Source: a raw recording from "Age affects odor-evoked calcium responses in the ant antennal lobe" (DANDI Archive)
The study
The authors image odour-evoked calcium signals in the antennal lobe of living clonal raider ants (Ooceraea biroi), asking whether odour coding differs between workers about two weeks old (nurse-like) and two months old (forager-like). Five general odorants, two alarm pheromones or paraffin oil solvent are given, with odours at 3% or 48%.

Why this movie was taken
It is one of many recordings in that collection, not chosen for what it shows. A 61-day-old worker receives 3% isopropanol, a general odorant, triggered from 2.4 to 7.4 s. GCaMP6s in Orco-positive olfactory sensory axons reports calcium in the glomeruli. Two-photon, right lobe; up is lateral, right anterior (may be rotated or mirrored). Top row: mean of 4 planes 25-70 µm deep; bottom: 4 planes 85-130 µm. Left: fluorescence; right: dF/F against the first 3 volumes (dark grey no change, brighter a rise, black a fall). 40 volumes, 1.21 s apart, 0-47.18 s; 0.385 µm per pixel. Only 8 of 33 planes are used, so some glomeruli are missed. Planes are aligned in x and y only; depth shifts can cause mottling or flicker, and bleaching slow dimming.

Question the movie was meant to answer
Does fluorescence in this older ant's lobe change around the isopropanol stimulus, and if so where and when?

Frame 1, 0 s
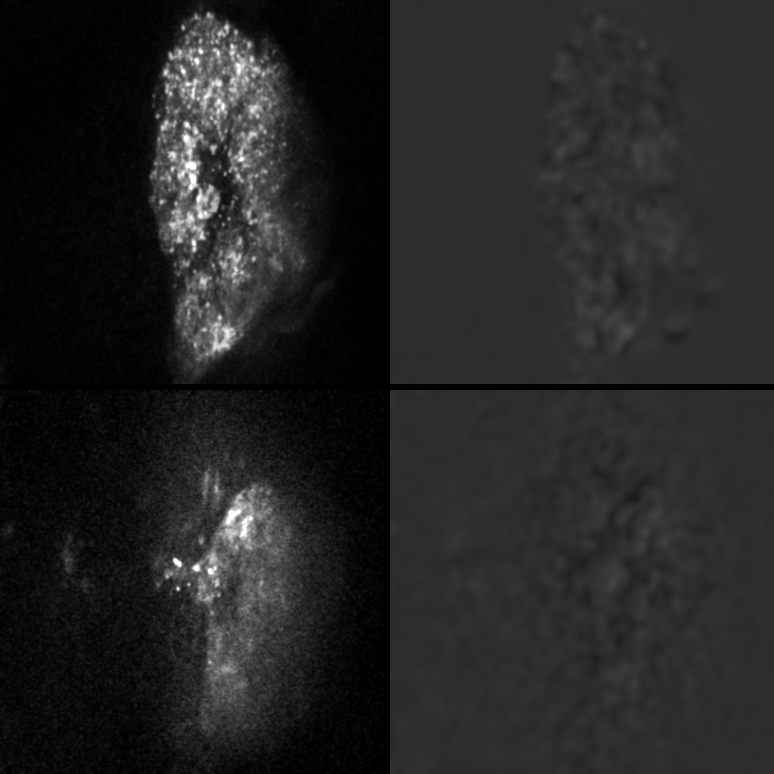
The olfactory sensory axons are at rest, about 2.4 s before isopropanol is triggered. These neurons have their cell bodies in the antenna and send axons into the antennal lobe, where, as known from other work, axons sharing a receptor generally converge on one glomerulus; this species has roughly 500. An odorant opens receptor-Orco cation channels, spikes travel to the terminals, and calcium enters there to drive transmitter release. GCaMP6s therefore reports the input to each glomerulus, which local inhibition can reduce, and not the output of projection neurons.

In the shallow planes, labelled terminals form a dense, punctate rind around a darker core, which probably holds unlabelled interneuron and projection-neuron processes; a compact bright unit beside the core looks like a single glomerulus. Deeper, signal is dimmer and more diffuse, partly from scattering, with a brighter cluster at the lateral end and small bright spots at the medial-lateral middle that may be axon bundles or terminals.

Resting brightness reflects indicator amount and axon density as well as calcium, so bright glomeruli are not necessarily active. dF/F shows only faint mottling, as expected because this volume belongs to its own baseline. The test is whether 3% isopropanol recruits a few glomeruli, many, or none visible here.

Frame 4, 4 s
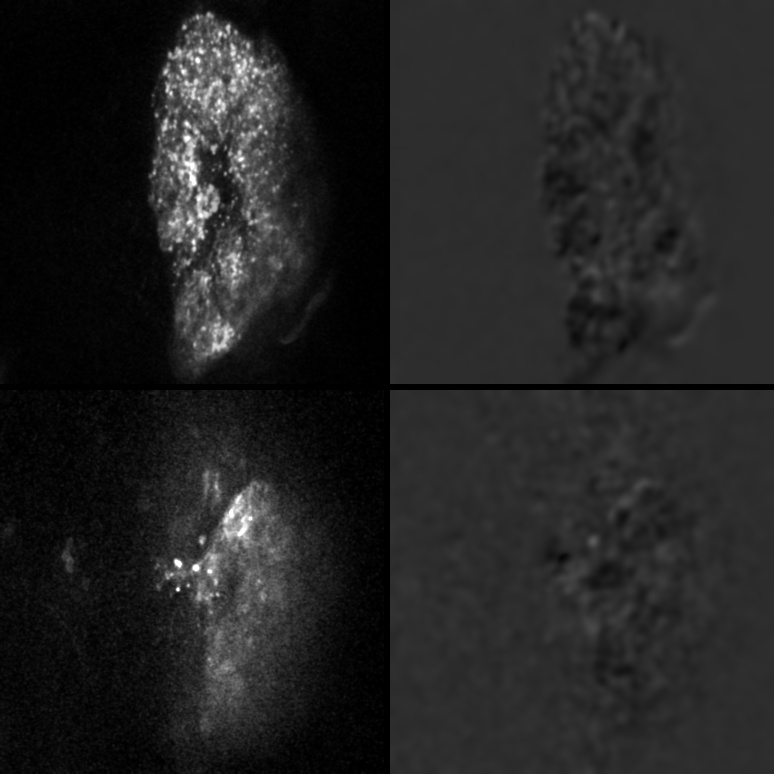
The sensory axons show no convincing calcium rise about 1.2 s after the isopropanol trigger: no glomerulus-sized unit brightens, and the compact unit beside the core looks unchanged. Instead, fluorescence falls modestly in patches at the lobe's medial end and along its posterior edge. Some of this patchy dimming was already present by 2.4 s, essentially at the trigger, so it is hard to credit to the odour.

Tissue movement in depth is the likelier cause. A curved strand just outside the anteromedial border, faint at rest, has become sharper and brighter, and around the deep bright spots falls sit beside small rises, as when structures shift through the focal planes. Brain movement from muscle contraction, haemolymph pumping or breathing could do this, though the frames cannot say which. Reduced terminal calcium through inhibition remains possible but would not explain the strand. The odour may also still be reaching the antenna, and GCaMP6s rises slowly, so a response could yet appear.

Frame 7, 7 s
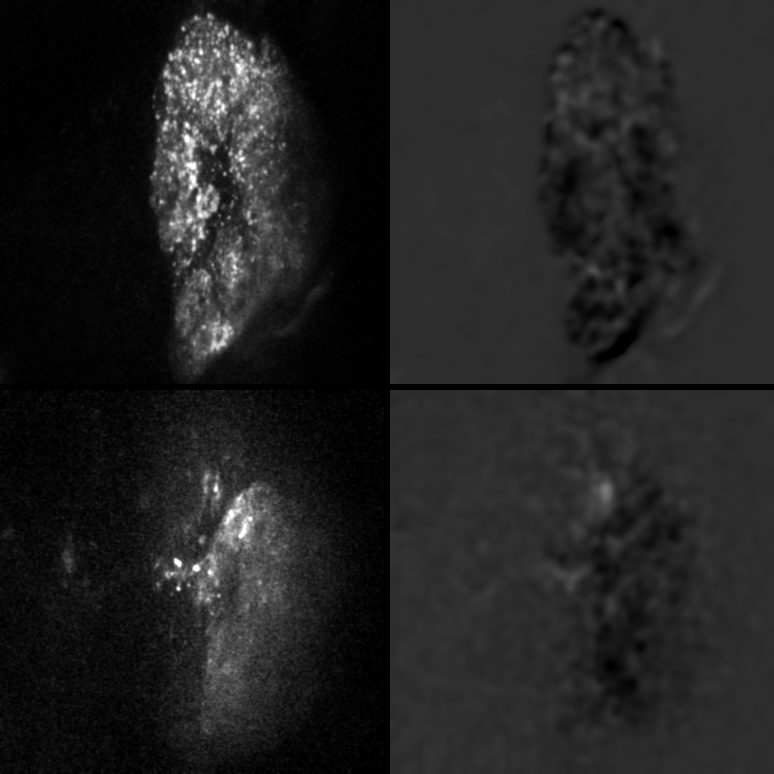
The sensory axons now offer two candidate calcium rises, both just before isopropanol shuts off. In the shallow planes, a small elongated unit at the anterolateral edge, about 3 by 7 µm and faintly outlined at rest, is about 13% below baseline at 6 s but a third above it at 7 s, while the labelled tissue around it stays slightly dim. A rise confined to one existing unit is what calcium entering the terminals of a small glomerulus, or part of one, would give. In the deep planes, a pair of streaks posterior to the bright lateral cluster rises by about 10% at 6 s and 19% at 7 s, but neighbours change with it, so tissue sliding into focus is at least as likely there.

Both start more than 3 s after the trigger. That delay does not exclude odour drive: in another ant of this collection, a clear glomerular rise to 48% ethylpyrazine also began at 6-7 s.

Most other terminals lose signal. The dimming held steady at 5 s, then deepened across both depths at 6-7 s, too abruptly for simple bleaching. A dark crescent along the anteromedial border, beside the outer strand, suggests the lobe's edge has moved. The compact unit beside the core shows no rise.

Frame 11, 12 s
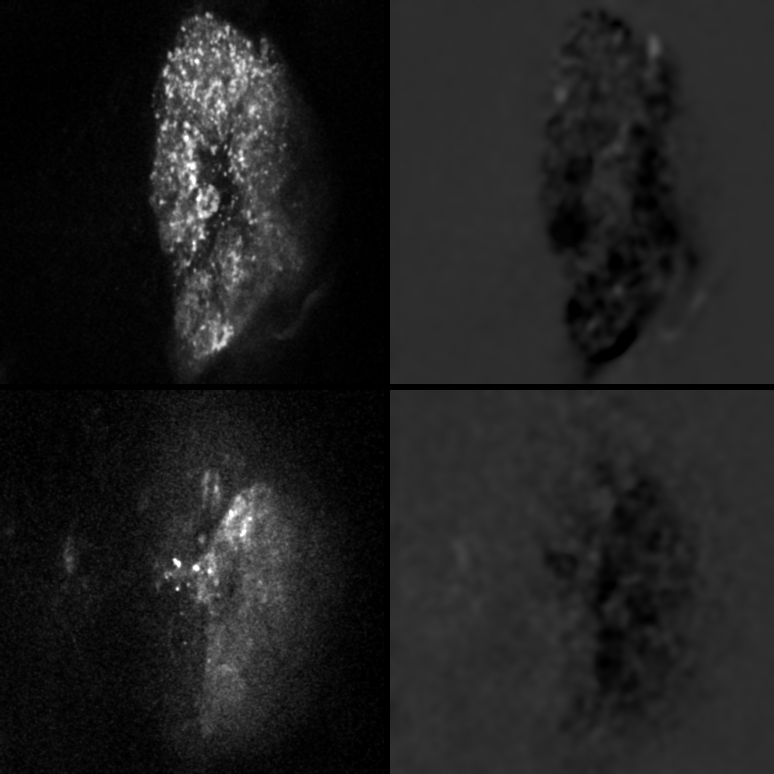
One small unit at the anterolateral edge now gives the best candidate for odour-driven calcium, although most of the sensory axons show none. It reaches about 75% above baseline at 8 s, just after isopropanol ends, and is still about 60% up at 12 s, while the tissue around it stays at or below baseline and keeps its pattern. Calcium in a small set of terminals that builds late and outlasts the odour would look like this; odour lingering at the antenna or slow calcium clearance could prolong it. A depth shift confined to that edge cannot be fully excluded.

The deep streaks behave differently. They drop to about 3% by 8 s and slightly below baseline by 12 s. The small rise beside the deep bright spots vanishes in the same step from 7 to 8 s, so a shared focus shift is the likelier cause.

Elsewhere, the shallow lobe dims in one step between 8 and 10 s, doubling its average loss to about 12%, and the anterolateral unit briefly dips with it. A step within one volume points to movement rather than bleaching. A rounded fall on the posterior side, deepening steadily since 4 s, levels off near 24% at 11-12 s. Because it began during the odour and similar falls line the anterior side, it need not be post-odour inhibition. The compact unit shows no rise.

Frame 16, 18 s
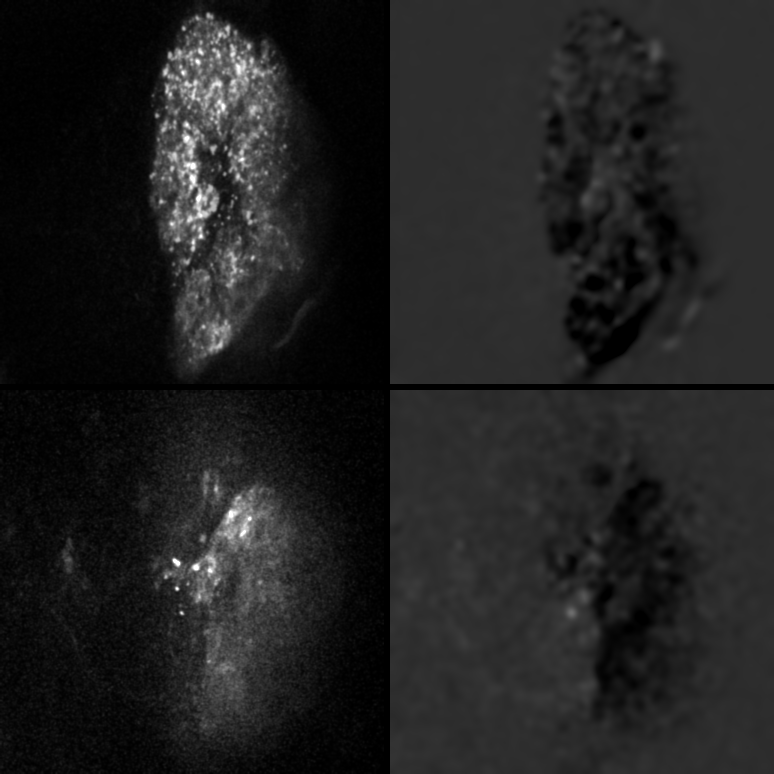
The anterolateral unit stays 50-75% above baseline 6-11 s after isopropanol ends, while the rest of the labelled terminals show no coordinated calcium response. A slow, single-unit plateau fits lingering odour or sustained terminal calcium, and is longer than GCaMP6s decay alone should produce. A lasting local change of focus remains possible, although neighbouring puncta keep their pattern.

The deep streaks lose support as a response. They return only to baseline at 13-15 s, then sit about 12% below it by 18 s, so they wander with no odour on.

Dimming in the deep lateral cluster deepens to about a fifth of its signal at 16 s. The rounded posterior fall in the shallow planes holds at 21-25%, and the anteromedial crescent remains dark as the outer strand changes shape. The compact unit beside the core keeps its ring-like outline and its resting brightness.

From 17 s, and clearly by 18 s, a small spot medial to the deep bright spots brightens, to about 80% above its faint baseline, with a weaker neighbour beside it and new falls close by. These are probably axon profiles entering focus; a late calcium rise in a few axons is not excluded.

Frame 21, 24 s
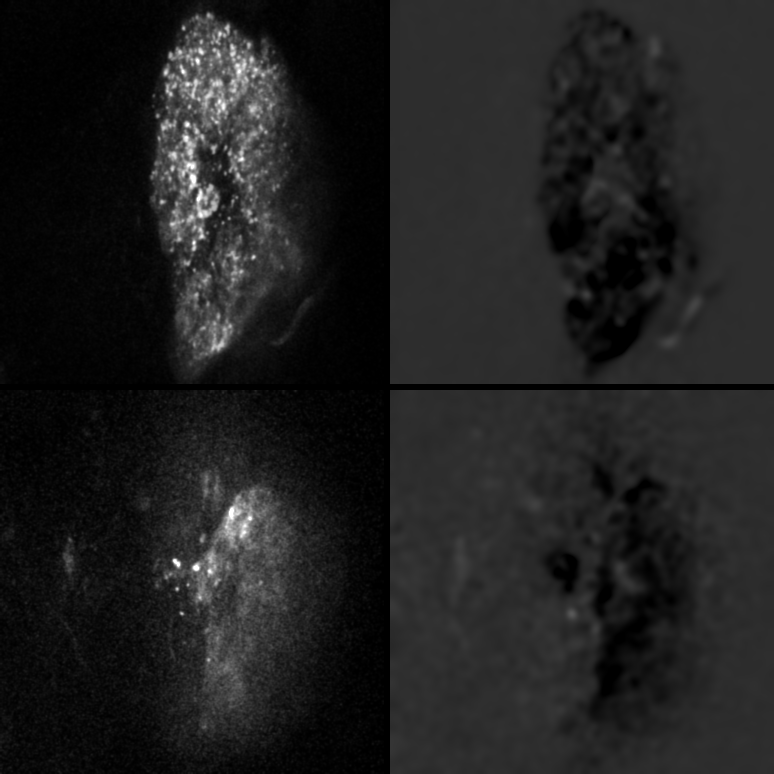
The anterolateral unit now loses its extra signal, from about 60% above baseline at 19 s to just under 40% at 24 s, with a deeper dip at 22 s as the surrounding tissue dims too. Gradual decline without loss of outline fits calcium being cleared from a few terminals, 11-17 s after isopropanol ended. No wider population of sensory axons joins it.

In the deep planes, the axon profiles medial to the bright spots fluctuate instead of following the odour. The brighter spot doubles its faint resting signal at 22-23 s, then drops to about 50% above it at 24 s; its neighbour flickers with it. As they drop, a rounded fall beside them becomes sharp and deep, and a spindle-shaped process well posterior to the lobe has brightened since 21 s. Structures inside and outside the lobe changing together favour displacement, though fluctuating spontaneous activity in a few axons remains possible.

The deep lateral cluster recovers from about 21% below baseline at 16 s to 9% below at 22 s. Bleaching cannot restore signal, so part of the earlier loss was reversible. In the shallow planes, medial and posterior falls persist, and the compact unit keeps its ring at resting brightness.

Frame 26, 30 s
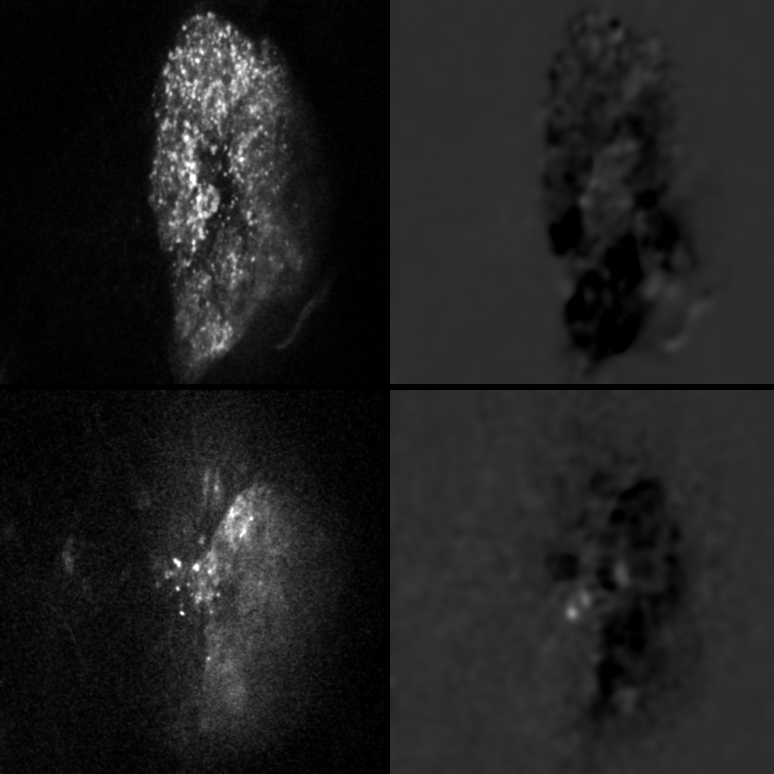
A few deep axon profiles now show the strongest localised rise of the recording so far, but the sensory axons as a population show no odour response. Two adjacent spots medial to the bright deep spots brighten in one step between 24 and 25 s, the brighter from about 50% to 170% above its faint baseline, and stay raised through 30 s.

This step comes about 18 s after isopropanol ended and follows smaller flickers since 18 s, so it does not fit simple odour drive. In the same step the neighbouring rounded fall shrinks and the spindle-shaped process outside the lobe fades, so axons shifting into focus are the likelier cause. Spontaneous firing in a few axons remains possible, as the two spots vary in relative brightness.

The anterolateral unit, by contrast, continues its slow decline, to 20-25% above baseline, and takes no part in the deep step. In the shallow planes, the rounded posterior fall deepens to about a third below baseline, and the medial falls largely merge by 30 s. The compact unit keeps its ring and stays near its resting brightness, so it gives no sign of activation.

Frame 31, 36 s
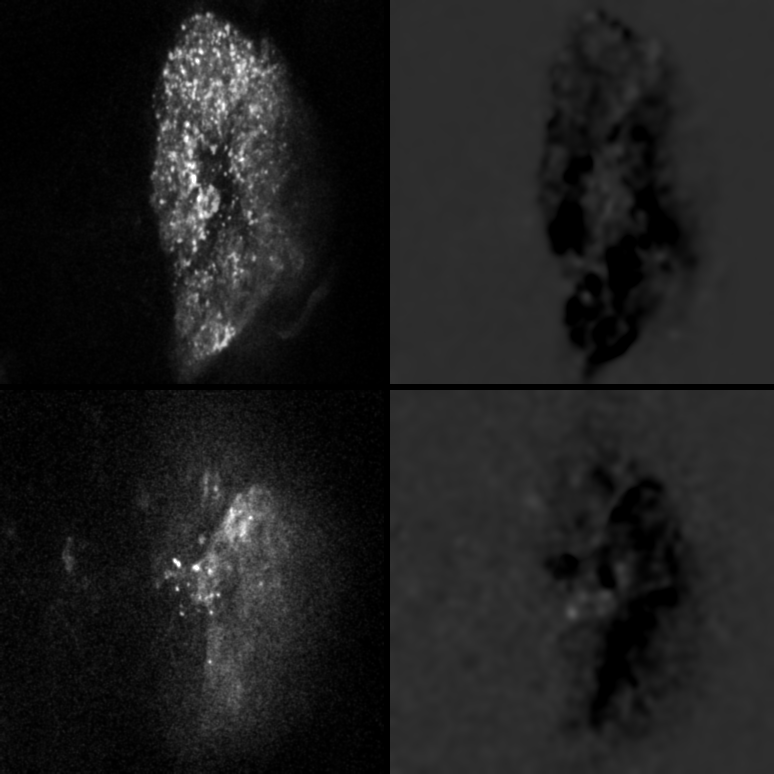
The sensory axons still show no coordinated calcium rise, now 23-29 s after isopropanol ended, and the late rise in the two deep axon profiles is subsiding. Their rise spreads to adjacent profiles on the anterior side at 31 s, then weakens to a faint cluster by 36 s. At the same 31 s step, the medial part of the deep lobe dims sharply, then only partly and briefly recovers. Opposite changes this close together and this abrupt fit tissue shifting through focus better than odour drive, though spontaneous firing in a few axons is not excluded.

The anterolateral unit falls from nearly 30% above baseline at 31 s to about 5-15% by 35-36 s, so its signal has almost cleared.

The outer strand supports movement: it dims at 33 s, returns at 34 s and has nearly faded by 36 s, while the anteromedial falls beside it extend and join. In the shallow planes, the posterior fall also spreads laterally. These persistent losses may include bleaching or reduced resting calcium, which this recording cannot separate from displacement. The compact unit stays near or slightly below its resting brightness.

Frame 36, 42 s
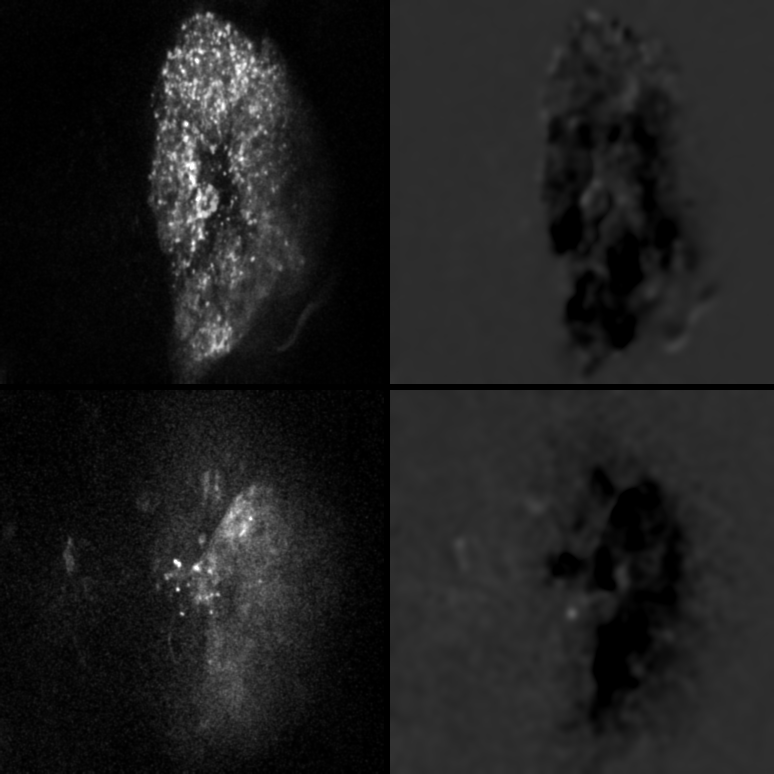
The sensory axons still show no coordinated calcium rise 29-35 s after isopropanol ended, and part of the deep lobe repeats an earlier pattern that points to reversible movement. The more anterior axon profiles medial to the bright deep spots rebound at 38-39 s, then fade, leaving one small spot by 42 s. As they brighten, the neighbouring rounded fall shrinks; as they fade, it enlarges, and the spindle-shaped process outside the lobe dims and then brightens at 42 s. The same structures changed in this way around 24-25 s, as expected if tissue shifts back and forth through focus.

The most medial spot follows this pattern only loosely: it declines to 41 s and begins to brighten at 42 s, while the fall is deep. It may lie at another depth, or a few axons may be firing spontaneously.

In the shallow planes, the anterolateral unit is within 20% of baseline. The outer strand returns from 38 s and stays clear, and the medial-edge falls lessen by 42 s, including the anteromedial crescent. The compact unit keeps its ring without a rise. Falls spreading across the lobe's middle and the broad deep dimming may include bleaching.

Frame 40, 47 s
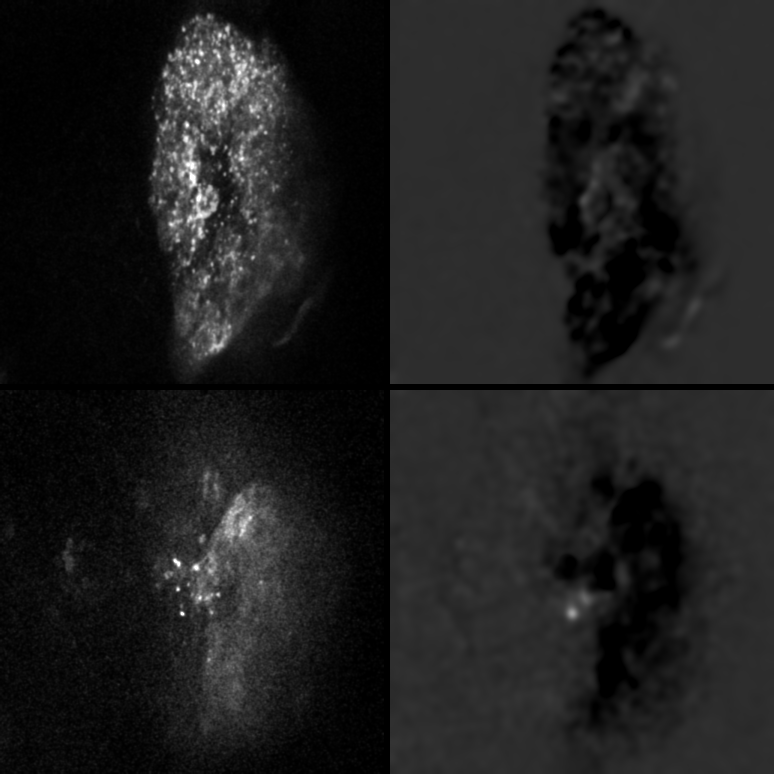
The sensory axons end the recording with no lobe-wide isopropanol response, and the anterolateral unit is back at baseline. In the deep planes, the most medial axon spot brightens from 44 s while the neighbouring rounded fall is still deep and the spindle-shaped process outside the lobe is still visible. It peaks at about 165% above its faint baseline at 46 s, when adjacent profiles join it as a cluster, the fall shrinks and the outside process fades. By 47 s the cluster weakens and the fall partly returns. The shared step at 46 s favours tissue moving through focus, as at 24-25 s. The spot's earlier climb does not follow those neighbours, so a different depth or spontaneous activity in a few axons remains possible.

The shallow outer strand also nearly vanishes at 46 s and returns at 47 s. The medial-edge falls merge again by 44 s, and the lateral tip dims by 47 s, perhaps with bleaching.

Fluorescence therefore changes widely, mostly downward. Only the anterolateral unit rose near the stimulus and then declined slowly; weak input, unsampled glomeruli or movement could still hide other responses.

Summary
Olfactory sensory neurons in the antenna carry odour signals along Orco-positive axons to glomeruli, where spikes admit calcium and trigger transmitter release. GCaMP6s reports that input, which local inhibition can reduce. At rest (0 s), labelled terminals formed a dense shallow rind around a darker core, with a dimmer deep lobe and bright axon-like spots. Patchy dimming began by 2.4 s, essentially at the isopropanol trigger. The main candidate response was a small unit at the anterolateral edge of the shallow planes: it rose by a third at 7 s, reached about 75% at 8 s, stayed 50% or more above baseline for most of the time to 21 s, and declined to baseline by 44 s, while tissue around it did not rise. A pair of deep streaks rose by 19% at 7 s and was almost back to baseline by 8 s. Most other terminals dimmed, partly in steps at 6 and 10 s, to average losses of about 17% in the shallow planes and 21% in the deep planes. Deep axon profiles flickered from 18 s and peaked at 25 and 46 s, long after odour offset. Partly reversible movement through focus probably dominates, with some bleaching likely.

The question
Fluorescence does change around the stimulus, but this movie only partly answers whether the sensory axons respond. The anterolateral unit at 7-8 s is the best candidate. Its late start and long tail resemble a clear glomerular rise to 48% ethylpyrazine in another ant of this collection, which began at 6-7 s and outlasted the odour. However, the matching site did not rise around the odour in a second 3% isopropanol trial from this ant, and it brightened late in that trial with no odour on. The response is therefore plausible but unconfirmed. The deep streaks are weaker evidence: their site swings by similar amounts in this ant's other trials, once by the time of the trigger. The falls at 7 s sit beside a displaced anteromedial border, and those at 24, 36 and 47 s persist or spread long after offset, so they cannot be assigned to odour-driven inhibition. The rest of the sampled lobe shows no convincing rise.

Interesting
1. *Anterolateral unit, 7-30 s.* It could be a small glomerulus, or part of one, driven by isopropanol. Confidence is low to moderate, because the neighbours stay flat but a repeat trial does not match. Repeated isopropanol and paraffin oil trials, with all planes and a calcium-insensitive marker in the same axons, would show whether the rise follows odour or focus.

2. *Recurring bright axon profiles, from 18 s.* These could include spontaneous firing. Shared steps with a process outside the lobe at 25 and 46 s make movement more likely, but the most medial spot follows those neighbours only loosely (moderately unsure). Odour-free recordings with depth correction, then antennal nerve block, would test this: spikes from the antenna should stop, while movement should continue.

3. *Ring-like compact unit beside the core (visible throughout).* Its rim stays brighter than its centre and its signal stays near baseline, so it gives no sign of responding. Sensory terminals may occupy the rim of this glomerulus, leaving a centre for projection-neuron or interneuron processes; in honeybees, labelled sensory axons were mainly restricted to the outer regions of glomeruli [PMC4148592]. High-resolution imaging of fixed tissue, co-labelling sensory axons, projection neurons and synapses, would test it.

